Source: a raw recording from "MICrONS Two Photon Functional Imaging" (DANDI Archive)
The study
In the MICrONS project, excitatory neurons in about a cubic millimetre of one male mouse's visual cortex (P75 to P81), where the primary and three higher visual areas meet, were imaged over several days with a two-photon mesoscope. The same tissue was later reconstructed by electron microscopy, to relate visual responses to synaptic wiring.

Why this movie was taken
It is one of many planes sampling the volume, and was not chosen for what it shows. The mouse was awake and head-fixed on a treadmill, with the screen in its left visual field. Excitatory neurons express GCaMP6, which brightens as calcium rises with firing. Single fluorescence panel, one plane 280 µm deep, 1100 x 620 µm, 2.5 µm per pixel; 188 frames over 59.39 s (about 0.32 s each). Screen: rendered 3D scene until 3.8 s; sports video 3.9-13.8 s; film excerpts 13.9-23.9 and 24.0-34.0 s; sports video 34.1-44.0 s; film excerpts 44.1-54.1 s and from 54.2 s past the end. Treadmill speed and pupil radius were also recorded. Two raw frames averaged per frame, 0.6 px smoothing, fixed contrast, gamma 0.8; no motion or bleaching correction; possibly rotated or mirrored.

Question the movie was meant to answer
Which neurons in this plane change in brightness, when, and is there any relation to the screen content or the animal's state?

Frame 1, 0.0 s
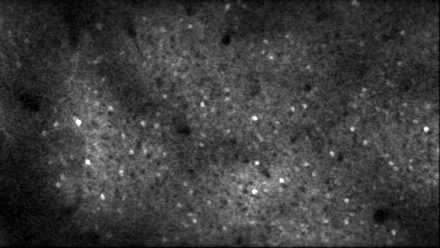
This plane cuts through mouse visual cortex about 280 µm down, probably deep layer 2/3 near the layer 4 border, where pyramidal cells combine feedforward visual drive, recurrent input from neighbours and feedback from other areas. When one of these cells fires, calcium enters through voltage-gated channels and binds GCaMP6. The indicator brightens within tenths of a second and fades more slowly, so each burst leaves a transient that outlasts its spikes. The recording asks which cells do this as the screen passes from a rendered scene to sports and film clips, and whether running or arousal, known to change cortical gain in other work, also plays a part.

At the start, with the rendered scene on screen, activity looks sparse: a dozen or so somata stand out strongly among many faint ones, some of them rings because the indicator is largely kept out of the nucleus. The brightest, filled cells may be firing, but high expression or indicator in the nucleus would look the same, and only change over time can separate these. The diffuse glow between somata is neuropil, the pooled signal of dendrites and axons; its patchiness probably reflects uneven expression and overlying vessels. Small dark spots are probably unlabelled cells or nuclei, and the larger dark gaps blood vessels.

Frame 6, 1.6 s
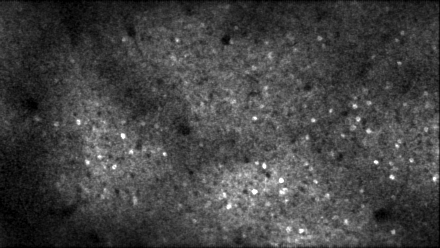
The active set of pyramidal cells is turning over within a second or two while the same rendered scene stays on screen. Several somata bright at the start fade, including one near the far edge that is faint by about 1 s, so their brightness was at least partly calcium from recent firing. Others build up over two or three frames, as expected when a run of spikes loads calcium faster than the cell clears it. Scattered cells on both flanks and in the centre join at different moments, mostly after 0.6 s. Beside a small dark gap in the lower cluster, one soma fades as its immediate neighbour rises. Both are visible together at 1 s and vessels stay put, so this is two cells rather than tissue movement.

Staggered onsets suggest neurons tuned to different features or positions in the changing scene. Neuropil brightens mainly in and around the lower cluster, by about a quarter by 1.6 s, and hardly at all in the side patch, so the pooled drive is rising locally there. The mouse is standing still with a wide pupil, so running does not explain this. Two central somata stay bright throughout, so sustained firing and high expression remain unresolved there.

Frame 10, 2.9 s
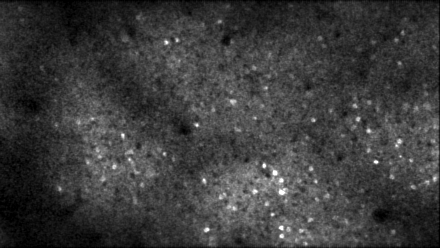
The population is handing activity from one set of pyramidal cells to another, while the pooled drive appears to ease under the same rendered scene. The neuropil glow dims between about 1.9 and 2.9 s, most clearly in the side patch and around the lower cluster. Several somata in that patch fade with it, as does a bright central soma, so part of their earlier brightness was calcium now being cleared.

Other cells rise against this trend. A soma beside the small dark gap in the lower cluster starts at 1.9 s and is strong by 2.2 s, another beside the larger central vessel appears at 2.5 s, and others join near the cortical field's edges, most staying bright. Opposite changes in near neighbours argue against a uniform drop in excitation or bleaching; changing visual features probably select the cells, while a falling shared input could lower the neuropil. The pupil is still wide and the mouse is not running. No clip change has occurred, so the screen transition cannot explain this turnover.

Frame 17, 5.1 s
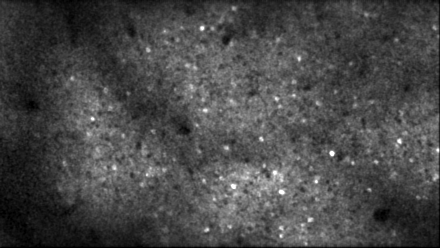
The visual cortex gains pooled drive and recruits new pyramidal cells shortly after the rendered scene gives way to the sports video at about 3.9 s. Neuropil stays low up to the cut, edges up by 4.4 s and is clearly brighter across the plane by 4.8 to 5.1 s, so the earlier dimming was not bleaching. Many axons and dendrites probably gained calcium together, from the new image and its motion, or from a change in state.

Among somata, much of the previous group decays: the cell beside the central vessel fades mostly after 3.8 s, and the upper pair is faint by 4.4 s. New cells, mostly dim before the cut, ignite in two steps, some by 4.8 s and more at 5.1 s, spread across the plane as expected if the new features recruit different neurons. Some lower-cluster cells stay bright through the cut, so the replacement is partial. One persistently bright central soma dims partly, so some of its signal was activity.

The mouse is not running, but its pupil is narrowing from wide during the same seconds, from falling arousal or a brighter screen. One transition cannot separate stimulus from state.

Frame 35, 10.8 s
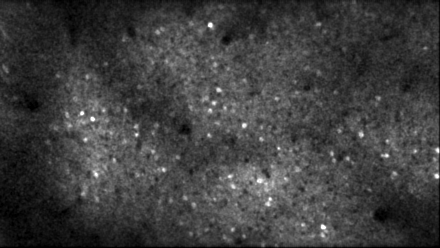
The cortex keeps recruiting new pyramidal cells within the sports video, so turnover doesn't need a clip cut. Broad neuropil drive stays high to about 6 s, eases by 8 s, partly recovers around 9.5 to 10 s, most in the side patch, then falls again. One of the recording's larger bursts of somatic onsets so far, spread over the side patch, mid-plane and far flank, comes with that recovery near 9 to 9.5 s. The treadmill is still and the pupil is settling at a small size, so this looks more like drive from scene motion or gaze than a swing in arousal.

Individual cells keep their own schedules. In the side patch, one soma is bright by 7.0 s and largely gone by 8.9 s, just as its faint neighbour becomes strong and stays so. Another has fired since before 6 s, and a cell beside a thin vessel stays active from 6.0 s, joined at 8.9 s by the cell next to it. Signals lasting several seconds probably need repeated spiking, not one slow decay. The strong cell on the opposite flank fades after 8 s, and the persistent central soma dims by 10.8 s, so part of its signal was calcium too.

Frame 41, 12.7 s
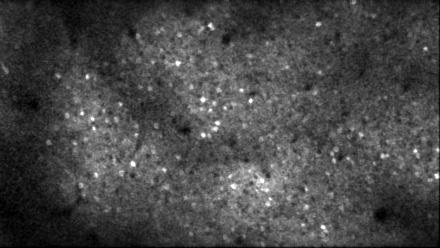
The cortex recruits another pyramidal group while the sports video continues, in two plane-wide steps near 11.4 and 12.7 s, with the strongest responder beside the central vessel. That soma goes from inconspicuous to very bright in a single frame at 11.4 s, consistent with a burst of spikes, and stays bright to 12.7 s; a close neighbour rises with it. At the same moment cells in the side patch, on the far flank and in the upper plane also brighten. More follow: one just above the vessel pair strengthens from 12.1 to 12.4 s, two farther away build up at 12.4 to 12.7 s, and a side-patch soma, an upper soma and one in the lower cluster are suddenly strong at 12.7 s. Meanwhile a nearby soma bright at 10.8 s fades gradually after 11.1 s, as expected when firing stops and calcium is cleared.

Side-patch neuropil brightens by about a sixth with the first step, so shared drive probably increased at once over much of the plane, from moving content or gaze; the pupil is small and the mouse stationary. Neighbours near the vessel probably share a region of visual space but differ in preferred features, so they join in sequence.

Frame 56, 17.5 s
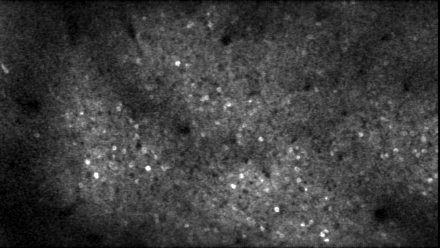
The visual cortex raises its pooled drive and recruits cells across the change from sports video to film at about 13.9 s, but much of this starts before the cut. Neuropil climbs from about 12.7 s, is already near its peak by 13.7 s, and tops out at 14.6 s. Two strong side-patch cells and one on the far flank also ignite by 13.7 s, so late sports content, gaze or internal drive must account for them. A central soma inconspicuous beforehand fires strongly right at the transition, and a few weaker cells join it. The group beside the central vessel, still active at 13.3 s, is mostly dimmer by 14.3 s as calcium clears.

The raised state is brief: neuropil drops by 15.2 s, the central soma loses about a third of its signal by then and most of it by 16.5 s, and the side-patch cells fade over the next second or so. A second group follows within the film, with cells in the lower cluster and toward the field's lower edge by 15.9 to 16.5 s, and two more in the side patch by 16.5 s. Most remain bright at 17.5 s although neuropil has dimmed, which argues for selective input. The mouse does not run and its pupil stays small and steady, so neither marks these changes; gaze remains unknown.

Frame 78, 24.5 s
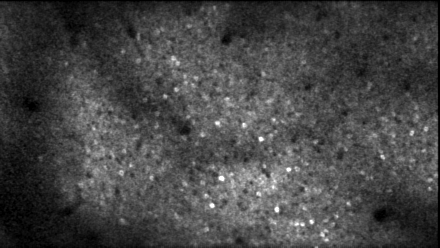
The cortex keeps replacing its active cells within the film while pooled drive stays almost level, then recruits a new group around the third cut at 24.0 s. The side-patch cells bright at 17.5 s fade over the next few seconds, and the brightest lower-cluster soma declines more slowly, lost by 22.2 s. Neuropil varies only slightly between 18 and 23 s, with a shallow low near 20 s and a small bump at 21 s. A cell on the far flank flares at that low, so single-cell input can change without a change in shared drive. A central soma nearly disappears at 19.7 to 20.3 s and is very bright again by 21.0 s, probably renewed firing.

Recruitment straddles the cut. One lower-cluster soma builds up from 23.5 s, before it; a central soma jumps in the frame that spans it; and another lower-cluster cell, active at 17.5 s and dim since, ignites in the next frame, when local neuropil also rises most. The later onsets suit a response to the new film, but the earliest do not, so the cut can claim only part of this rise. Pupil size is at its smallest and the mouse is still, so arousal is an unlikely driver. The reactivated cell may respond to features common to both moments.

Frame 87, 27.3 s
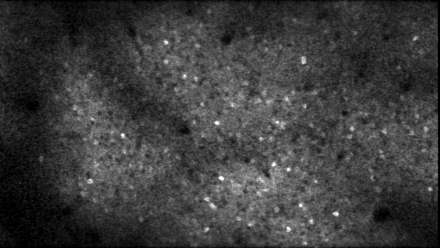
The cortex lets the response around the third cut decay and recruits new pyramidal cells within the film. Neuropil falls by 25.4 s, partly recovers across the plane at 26.4 to 26.7 s, then is dim again at 27.3 s. A bright lower-cluster soma fades over about a second and a half to a faint ring, showing that most of its signal was calcium and that its indicator is largely excluded from the nucleus. The row of cells near the lower edge fades over a similar time, and a central soma more slowly.

Meanwhile a cell beside the small dark gap in the lower cluster is active by 25.4 s and remains bright, probably through repeated spiking. Others join in steps: an upper pair by 26.0 s, a lower-edge soma and a side-patch cell by 26.4 s, and another side-patch cell by 27.3 s. The 26.4 s onsets coincide with the partial recovery of pooled drive, so shared input may have helped them; the earlier and later ones came while it was low, which favours selective visual input or gaze.

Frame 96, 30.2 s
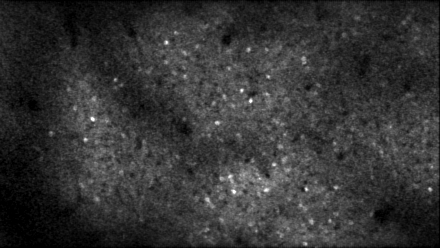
The cortex hands activity to new pyramidal cells within the same film, with no cut to trigger it. In the lower cluster, one soma flares by 27.9 s and fades over the next second or so, while its close neighbour strengthens from 28.3 s and stays bright. Another cell there flares at 27.6 s, weakens to about half by 28.9 s, then is bright again by 29.5 to 29.9 s, consistent with two bursts separated by partial calcium clearance. The brightest cell of 27.3 s decays gradually, and the long-active central soma dims after 28.6 s.

Elsewhere, a soma beside a small dark gap, weak at 28.6 s, is strong by 28.9 to 29.2 s, and a cell just above it follows by 29.5 s. In the side patch, two earlier cells fade as one becomes strong by 29.2 s and another joins by 29.9 s. Neuropil rises slightly in the side patch and lower cluster around 28 s, then dims steadily across the plane as these later cells fire, so selective input, from scene content or gaze, explains them better than shared drive. The pupil is still small and only starting to widen.

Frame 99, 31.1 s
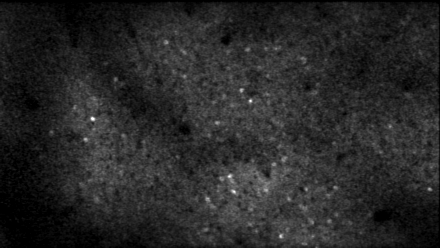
The cortex is losing pooled drive within the same film, and few new pyramidal cells replace those falling silent. Neuropil loses about a quarter of its displayed brightness across the whole plane from 30.2 to 31.1 s, so many axons and dendrites probably carry less calcium at once. Somata fade with it: one below the upper vessel, one beside the central vessel and several in and around the lower cluster lose brightness gradually. This fits firing that stops while calcium is cleared over about a second.

A side-patch soma holds its brightness, and one in mid-plane and one in the lower cluster fade only partly, probably through continued spiking. A cell near the lower edge emerges at 30.2 to 30.5 s and strengthens to 31.1 s, against the general decline.

Lower arousal is not the likely cause, because the recorded pupil widens from its smallest size at about this time and the treadmill registers a trace of movement. In primary visual cortex, arousal has been seen to cause depolarization followed by hyperpolarization, and in a higher visual area only hyperpolarization (PMC5883328), so rising arousal with reduced cortical activity is plausible here. The vessels hold their position, so tissue movement in the plane does not explain a loss on this scale.

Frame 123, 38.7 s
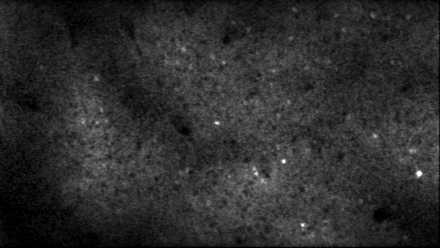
The cortex reaches its quietest state so far and stays near it for most of this interval. Neuropil bottoms out by 32.4 s, most somata are silent, and only a small lower-cluster group and a few central and side-patch cells remain, dwindling as calcium clears. Over the same seconds the recorded pupil widens steadily and the treadmill shows only a trace of movement in place of running. The mouse is probably more aroused yet its cortex is less active; in four other recordings from this animal, neuropil is likewise dimmer when the pupil is wide. Blood-volume changes that accompany dilation could also absorb some signal.

The cut to sports video at 34.1 s brings little: neuropil rises slightly from 34.0 to 34.3 s, and by 34.9 to 35.6 s a handful of somata on the far flank, near the upper and lower edges and in the side patch show modest signals. Most dim again by 37.5 s, while a cell near the central vessel stays active and one above the lower cluster strengthens. At 38.4 s, with no cut, neuropil brightens in a single frame and two far-flank cells that had faded reappear, one far brighter than before. Recurring features or gaze could have re-engaged them. The tissue texture shifts slightly then, so refocusing may add to the weaker rises, but not to so strong a one.

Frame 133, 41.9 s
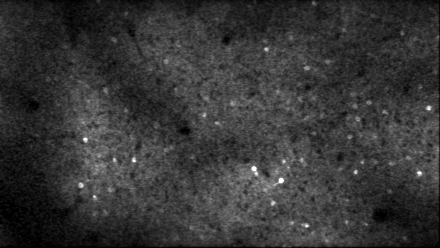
The cortex drifts into a quieter spell within the sports video, then recruits pyramidal cells across nearly the whole plane in about a second, with no cut. Neuropil dims modestly to about 40.7 s, the central soma fades gradually, and the strongest far-flank cell weakens but remains active. The first recruits show at 41.0 to 41.3 s: a soma near the far edge, one below the lower cluster and a dim ring in the side patch.

By 41.6 to 41.9 s, several side-patch somata are bright, most of them inconspicuous at 41.3 s, and two beside the small dark gap in the lower cluster are very bright, one with a short process, probably a proximal dendrite carrying calcium. Neuropil rises with them, by about a third on the displayed scale between 41.3 and 41.9 s, so pooled drive and selected cells increase together.

The treadmill is still, so running is not the cause. The pupil is at its widest of the recording so far, after twelve seconds of widening during which the cortex was quiet, so a further rise in arousal is not an obvious trigger either; a salient change in the video, a gaze shift, or release from the preceding suppressed state are better candidates.

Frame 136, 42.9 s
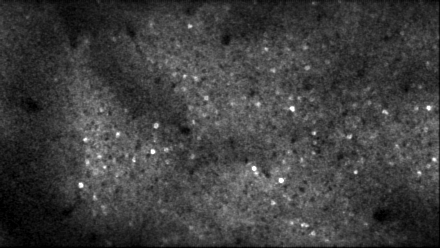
The cortex extends the widespread recruitment that began near 41 s, and pooled drive keeps rising with it, still without a cut. Neuropil, already up at 41.9 s, brightens further in every part of the plane to 42.6 and 42.9 s, so shared input has grown alongside the somatic responses rather than after them.

Pyramidal cells join in steps. A pair above the central plane appears at 42.2 s and strengthens by 42.6 s, when two side-patch somata also emerge, one very bright within a single frame. A mid-plane cell builds from 42.6 to 42.9 s, as a faint side-patch ring becomes a bright one. The long-active far-flank cell weakens, so this is turnover as well as growth.

The two somata beside the small dark gap in the lower cluster stay bright, but one's process fades by 42.9 s. Thin dendrites typically clear calcium faster than somata, though a slight focus shift could hide it. The mouse is not running and its pupil is near its widest, so scene motion, gaze or recovery from the quiet spell could drive this wave; its staggered, selective onsets suggest more than a uniform gain increase.

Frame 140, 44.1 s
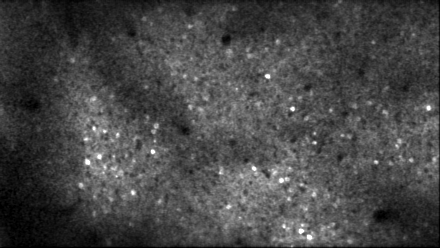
The cortex carries the wave that began near 41 s into fresh pyramidal cells during the last second of the sports video. A side-patch soma becomes very bright by 43.2 s and its neighbour strengthens from 43.5 s. One lower-edge cell flares at 43.5 s, followed by the cell beside it at 43.8 s, when a mid-plane soma and a lower-cluster soma also jump in brightness. Such one-frame rises fit bursts of spikes. Neuropil brightens across the plane and most around the lower cluster, by about a quarter, so local drive probably grows there too.

Other cells drop out: one of the two beside the small dark gap and a side-patch soma decline gradually as calcium clears, and of two close neighbours farther off, one dims as the other rises.

These onsets precede the cut at about 44.1 s, so the new film did not cause them. Cells joining at 44.1 s are also probably too early, given visual and indicator delays. Late video content, gaze or the cortex's recovery from its quiet state are likelier, as the mouse is still and its pupil is wide; this cautions against crediting every rise near a cut to the transition.

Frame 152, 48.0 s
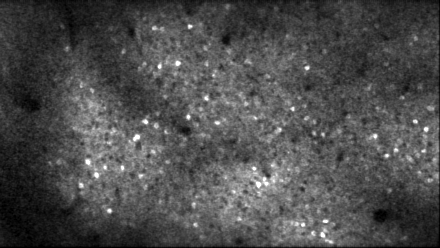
The cortex holds its pooled drive level through the cut at about 44.1 s, builds a new active set about two seconds into the film, and then raises pooled drive as well. The upper-central soma fades gradually and is down to half only by about 47 s, while a late side-patch recruit is faint by 46.1 s, so cells end their firing at different times.

A lower-cluster soma emerges as a ring by 45.4 s, is strong by 46.4 s and stays bright, probably through repeated spiking. By 46.1 s an upper cell, one beside a small dark gap and several on the far flank are active. A soma beside the central vessel and another nearby appear at 46.7 s and strengthen by 47.3 s; more mid-plane and lower-cluster cells join by 48.0 s.

Neuropil shows no surge after the cut itself, but from 47.0 s it brightens across the whole plane, by about a fifth at 48.0 s, and the number of bright somata grows with it. That delay favours film content or gaze over a response to the transition. The pupil is narrowing over these seconds with the mouse still, so a fall in arousal from its peak may also be letting cortical activity rebuild.

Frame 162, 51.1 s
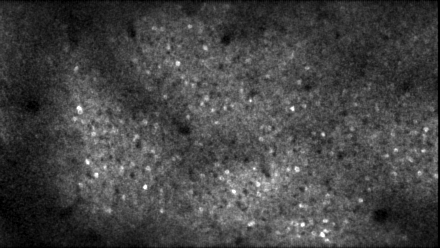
The cortex reaches its highest pooled drive of the recording so far, within the film and with no cut, then lets it fall. Neuropil peaks at 48.9 to 49.5 s in every part of the plane, when more somata are bright at once than at any earlier time. Recruitment near 48.6 s is plane-wide: strong somata appear in mid-plane, side patch and lower cluster, an upper one follows by 49.2 s, and several emerge on the far flank, including one near the field's edge and a clear ring. Such breadth suggests a large shared input, from scene content or gaze. The mouse is still and its pupil has narrowed, so this peak does not accompany rising arousal.

Most of this group weakens gradually from 49.5 s as calcium clears, and neuropil falls by 51.1 s. The previous side-patch pair and several upper cells fade too. New cells rise against that decline: a side-patch ring appears by 49.5 s and an adjoining soma is bright with it by 50.5 s, a cell beside the large lower vessel flares around 50.5 s, and a lower-cluster soma and another side-patch cell are bright by 51.1 s. A few lower-edge cells persist, probably by repeated spiking. Selective input could choose these cells while shared drive ebbs.

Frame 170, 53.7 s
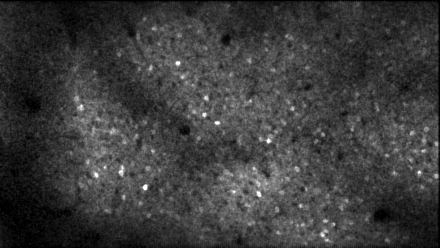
The cortex passes activity between neighbouring pyramidal cells late in the same film, before the 54.1 s cut, so that transition cannot be the cause. In the lower cluster, one soma jumps in brightness by 51.5 s, stays high to 52.7 s and then fades. The cell just below it, a faint ring until 52.4 s, fires strongly by 53.4 s. Their opposite changes at fixed positions point to separate cells with their own inputs. A ring nearby peaks around 51.8 to 52.4 s and decays gradually as calcium clears.

Near the central vessel, recruitment is also stepwise: one soma ignites by 51.5 s and slowly weakens, another appears at 52.7 s, and a third is strong by 53.4 s, as is a mid-plane cell farther away. The side-patch pair fades while other cells there rise from about 52.4 s, one of them bright at 51.1 s and dimmer between, suggesting renewed firing.

Neuropil dims by about a fifth meanwhile, favouring selective drive from film content or gaze; the pupil is still narrowing and the mouse does not run, so arousal is not rising.

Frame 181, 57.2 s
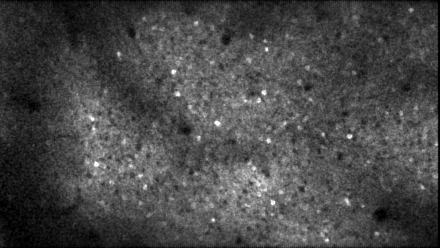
The cortex drops the late-film group around the cut at about 54.2 s, then builds a new active set under the next film, with pooled drive recovering later. The lower-edge group and many far-flank somata fade by 54.9 s, while the bright soma beside the lower side patch decays over about two seconds, so firing probably ends at different times. Neuropil keeps falling through the cut to a low at 54.9 s.

New pyramidal cells ignite against that low: a mid-plane soma is very bright in a single frame at 54.9 s and stays so, and a far-flank cell is strong by 55.3 s. At 55.6 s, a soma touching the central vessel, one in the lower cluster and one below it appear together with a brief plane-wide bump in neuropil; the vessel cell then weakens. Neuropil dips again at 56.2 s, then climbs steeply to 57.2 s as upper and side-patch cells follow.

The first onset, about 0.7 s after the cut, suits a response to the new film. The bump and the larger neuropil rise come about 1.4 s and 2.7 to 3 s after it, so they more likely follow later content or gaze. The pupil is small and the mouse still, so arousal is a weak candidate.

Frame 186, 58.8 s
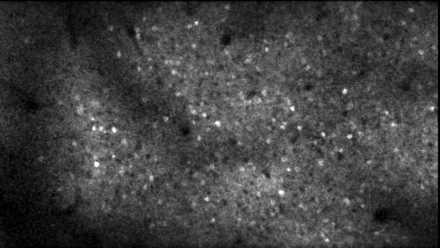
The cortex lets the late rise in pooled drive crest and fall within the film while pyramidal cells keep taking over from one another. Neuropil peaks at 57.5 to 57.8 s across the plane, then dims by 58.8 s, so the recovery seen at 57.2 s was brief. A soma at the patch's inner edge and one in the lower cluster flare at 57.5 s and fade over the next second, as calcium clears. Mid-plane cells ignite at 57.5 s and two adjacent side-patch cells follow by 57.8 s, as the earlier upper pair weakens.

New cells ignite even as neuropil falls: a lower-cluster soma by 58.4 s, a far-flank cell strengthening to 58.8 s and a side-patch soma appearing strongly at 58.8 s. The mid-plane soma active since 54.9 s has lost more than half its signal, as its firing wanes, while the cell near the central vessel that joined in the previous film stays bright, probably through repeated spiking.

The pupil is small and steady and the mouse is not running, so this brief swing in pooled drive is not tied to a visible change in state; film content or gaze explains it better. Across the recording, turnover continued with and without cuts.

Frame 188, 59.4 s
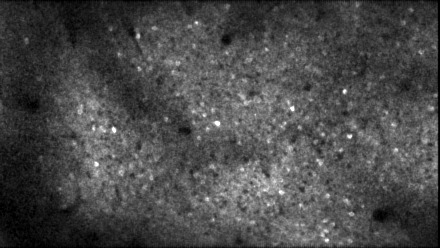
The cortex ends the recording still trading active pyramidal cells within the film, as pooled drive rebounds. Several mid-plane and far-flank somata are already weaker by 59.1 s, and a lower-cluster soma fades more gradually. Two adjacent side-patch cells and, less so, the bright one below them also dim, as expected when firing slows and calcium is cleared. The mid-plane soma that joined at 54.9 s is nearly back to baseline by 59.4 s, so its response lasted about four seconds.

Against this, a soma beside the thin upper vessel strengthens by 59.4 s, the newest side-patch soma stays bright, and a small group near the lower edge becomes clearer. Neuropil brightens in every part of the plane over the last two frames, by about a fifth in most of it, suggesting renewed shared input. But the central vessel changes outline and small dark spots sharpen then, so refocusing could explain part of this rise and some weaker onsets.

The cell near the central vessel stays bright, probably through repeated spiking. With no cut here and a small, steady pupil, scene content or gaze remain the leading candidates.

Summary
Pyramidal cells in this plane combine visual drive with local and feedback input; when they fire, calcium brightens GCaMP6 and then clears over about a second or more. For most of the minute the cortex kept a sparse, changing active set, with patterns largely replaced within about five seconds. Cells turned over within the first scene (0-3 s), then new cells and clearly brighter neuropil followed the first cut (4.4-5.7 s). Plane-wide steps of recruitment came within clips, as at 11.4 s and 48.6 s. From 30 to 41 s the cortex fell to its quietest state, lowest near 32.4 s, with only a handful of somata active, while the pupil widened and the mouse stood still. Broad recruitment from 41 s, without a cut, ended this spell, and pooled drive peaked at 48.9-49.5 s as the pupil narrowed. It was low again at 54.9 s and peaked briefly near 57.5 s. Some cells flared briefly; others stayed bright for seconds, probably by repeated spiking. Neuropil recovered repeatedly, so its declines were not simply bleaching.

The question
Partly answered. Scattered somata change in every clip, often within one to three frames, though few do so between 31 and 41 s. The link to clip changes is weak. Only the first cut is followed by a large neuropil rise (over a quarter within 2 s); the rise near 13.9 s began a second before the cut, those at 24.0 and 34.1 s are small and start at or just before it, and the last two cuts have none. Across 33 cuts in six recordings from this mouse, neither neuropil nor the number of cell onsets rose more than at other times. Individual cells may still follow content within clips; no clip is repeated, so tuning cannot be established.

Animal state shows more. Running is excluded: the treadmill never exceeds 0.2 cm/s in any 3 s average. The pupil narrowed from 41 to about 13 camera pixels by 24 s, widened to 41 by 42 s and narrowed to 17. Neuropil was lowest as it widened and recovered as it passed its peak (correlation -0.46). Four other recordings with large pupil swings show the same sign (-0.54 to -0.72), so wide-pupil periods tend to be quiet ones in this mouse. The slow pupil trace yields few independent swings, pupil size also follows screen brightness, and a fifth recording with a nearly constant small pupil still varied more than twofold, so state is not the only driver. Between 9 and 30 s here the pupil barely changed while cells kept turning over.

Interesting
First, pooled activity falls when the pupil dilates without running. In other mice, arousal depolarizes then hyperpolarizes primary visual cortex and only hyperpolarizes a higher visual area (PMC5883328). Blood-volume changes could add to the dimming. Fairly sure of the association, unsure of the cause; test with frame-rate pupil traces, all fields recorded together, area borders and a calcium-insensitive label.

Second, cells at matching positions are active in unrelated clips: a far-flank soma at 0.0, 19.4 and 48.0 s, an upper soma at 12.7 and 48.0 s, and a central soma at 12.7 and 31.1 s. About half of the clearly active spots rose in two or more clips. They may share feature preferences or be generally excitable. Moderately sure; test with repeated clips.

Third, neuropil and somata separate: a mid-plane soma is very bright at 54.9 s while neuropil is low. Selective input may be partly independent of pooled drive, which also includes axons from elsewhere. Fairly sure of the dissociation; test with neuropil-subtracted traces and axonal imaging.

Fourth, close neighbours take turns, as in the lower cluster at 51.5-53.4 s. This could reflect different tuning or, more speculatively, competition through inhibition. Sure of the timing only; test whether it recurs on repeats, then examine shared inputs and inhibitory connections in the matched electron microscopy.

